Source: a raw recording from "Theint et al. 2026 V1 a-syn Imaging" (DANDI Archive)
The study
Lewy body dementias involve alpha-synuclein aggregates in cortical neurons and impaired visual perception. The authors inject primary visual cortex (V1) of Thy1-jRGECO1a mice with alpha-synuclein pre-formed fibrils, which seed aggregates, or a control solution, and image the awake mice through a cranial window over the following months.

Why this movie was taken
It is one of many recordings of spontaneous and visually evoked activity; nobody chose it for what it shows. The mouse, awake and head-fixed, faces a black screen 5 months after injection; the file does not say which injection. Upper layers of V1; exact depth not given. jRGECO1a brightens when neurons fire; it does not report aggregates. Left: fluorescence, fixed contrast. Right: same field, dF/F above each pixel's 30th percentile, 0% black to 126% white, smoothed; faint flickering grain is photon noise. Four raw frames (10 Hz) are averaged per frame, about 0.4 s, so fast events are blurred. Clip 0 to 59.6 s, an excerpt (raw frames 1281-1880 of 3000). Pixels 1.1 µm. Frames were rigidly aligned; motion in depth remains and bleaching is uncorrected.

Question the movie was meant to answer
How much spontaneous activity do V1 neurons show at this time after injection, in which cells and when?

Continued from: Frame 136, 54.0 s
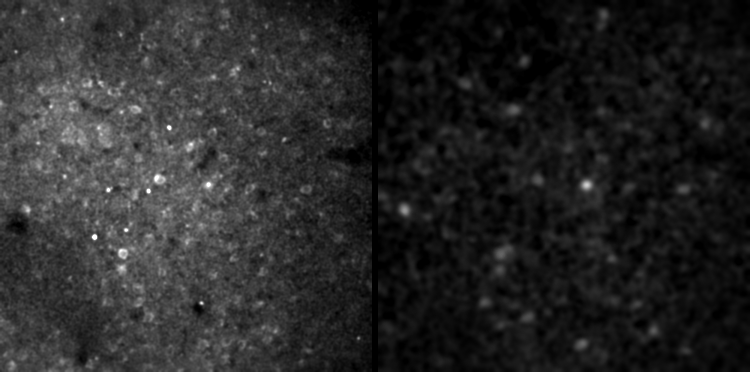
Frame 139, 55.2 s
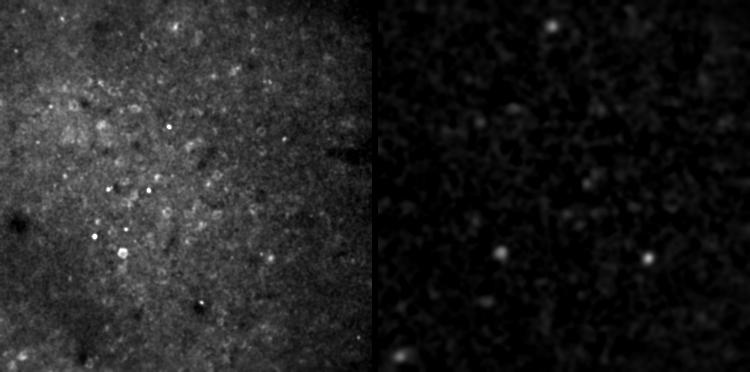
The network turns its diffuse, weak recruitment into strong firing by one neuron, then hands over to a few widely spaced cells as the neuropil quiets. A ring-shaped lower-left neuron, only weakly raised at 54.0 s, is strongly active at 54.4 s, reaches the top of the dF/F scale at 54.8 s and falls to partial signal by 55.2 s. Its soma stays in view throughout, so this is probably a burst, or several spikes over about half a second, followed by calcium clearance.

A neighbour above it rises briefly at 54.8 s. An upper neuron is prominent then too and persists, while lower-right and bottom-left cells strengthen by 55.2 s. Their rise as the neuropil falls suggests that individual cells can fire without broad local drive; the non-firing puncta hold steady, so a change of focus is an unlikely cause.

The compact right-of-centre signal from 54.0 s fades to about 40% of its peak within 0.4 s, an ordinary rate for a firing cell here, so the speed of its loss does not single out refocusing.

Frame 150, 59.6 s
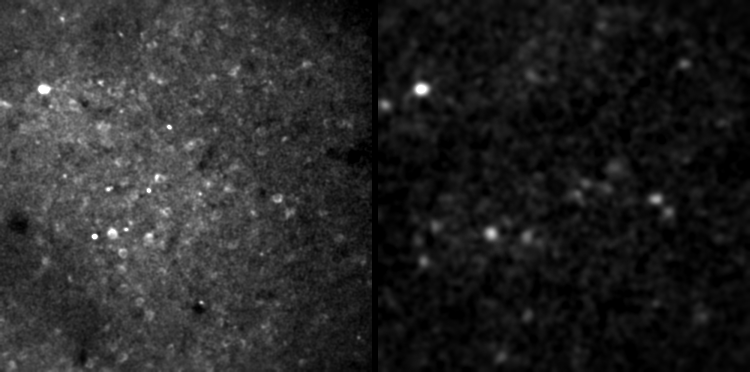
The network falls quiet for about three seconds, then re-enters joint firing as the excerpt ends. The lower-left ring-shaped neuron fades over several frames, still weakly raised at 56.0 s and at baseline by 56.8 s; for so fast a sensor this slow tail suggests a few further spikes. Most other cells active at 55.2 s are gone by 56.0 s.

Two right-margin neurons are then raised together from 56.8 to 58.0 s and weaken by 58.8 s. They appear in the same frame and hold nearly steady beside a large vessel-like gap, so local tissue movement is as plausible as sustained firing.

From 58.4 s the focal plane clearly shifts: the non-firing puncta lose about a quarter of their contrast and stay dim to the end, so the mouse probably moved. Neuropil rises diffusely from the same frame. A lower-left neuron and a cell near it fire at 59.2 s. By 59.6 s an upper-left soma jumps from baseline to the top of the dF/F scale, filling its ring, probably with a strong burst, as the lower-left neuron stays strong and a right-hand pair and several weaker cells join. Shared drive, perhaps linked to movement or arousal, probably recruited them, though the shift may inflate the weaker rises.

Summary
In darkness, these upper-layer V1 neurons, probably mostly pyramidal cells, fire from ongoing cortical and thalamic input and behavioural state. Spikes admit calcium, jRGECO1a brightens, and in Thy1-jRGECO1a mice the signal halves within 0.1-0.2 s once spiking stops (PMC6181368). Firing was mostly sparse and passed among scattered cells, with adjacent neurons often on separate schedules. Joint activations interrupted this, chiefly at 12.0 and 13.2, 22.4, 26.0-26.4, 28.4-28.8, 33.6-34.4, 35.6-36.4 (by far the broadest, with a rebound at 38.0) and 59.6 s. Most broke up within a second or two. Near-silence followed several, with the neuropil lowest at 23.2 s and almost as low at 21.2, 24.8, 39.6 and 50.0 s. In the first 35 s the neuropil rose and fell about every two seconds. One central soma stayed at the top of the scale from 35.6 to 38.0 s, probably through sustained spiking, and fired strongly again at 40.8-41.2, 43.2 and 45.6 s. Neuropil usually rose and fell with the number of active cells, consistent with fluctuating shared drive, perhaps recurrent or arousal-linked. Clear shifts in focus occurred at 35.6, 44.0 and from about 58 s, each with a neuropil rise, so the mouse may have moved then; the silences came with steady focus and are probably real.

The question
Partly. The movie shows sparse, intermittent activity: typically about four clearly active cells at a time, about a dozen or more in the larger events and about 25 at 35.6-36.4 s. Active cells are scattered across the field, and some return. Frames at 12.0-13.2, 35.6-36.8 and 59.6 s show joint firing; 21.2, 23.2, 25.2 and 50.0 s show quiet. Firing rates, the silent fraction and precise order remain unknown: calcium is an indirect readout, averaging hides fast events, and steady firing would merge into the baseline. The movie cannot link activity to alpha-synuclein, because the injection is unknown, aggregates are unseen and there is no comparison animal with a known injection.

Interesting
1. Some neurons may be recurring members of joint activations. The group active at 12.0-13.2 s shares seven cells with 45.2-46.0 s and six with 59.2-59.6 s, including an upper-left soma, a right-hand neuron and a lower-left neuron, about twice what each cell's overall activity predicts. The large 35.6 s event shows no such excess. This could reflect a preferred ensemble or simply excitable cells. Confidence: high that the cells repeat, low for an ensemble. Test full-recording traces against shuffled event times, with depth correction.

2. Somatic firing and neuropil usually move together but can separate. About six cells were active from 45.2 to 46.0 s with little neuropil rise, and others strengthened at 55.2 s as neuropil fell. Local spiking and broad synaptic input may vary independently. Confidence: low to moderate. Test with multi-plane imaging, pupil and running records, and axonal sensors.

3. Intense puncta persist through activity and silence. jRGECO1a is known to collect in lysosomes (PMC4846379, PMC6181368), so sensor in lysosomes is the leading explanation, with lipofuscin possible; a change in their number could matter if protein clearance is impaired. Confidence: high that most are not firing cells, moderate on identity. Test with emission spectra, LAMP1 and phospho-synuclein staining, and uninjected or sensor-negative mice.

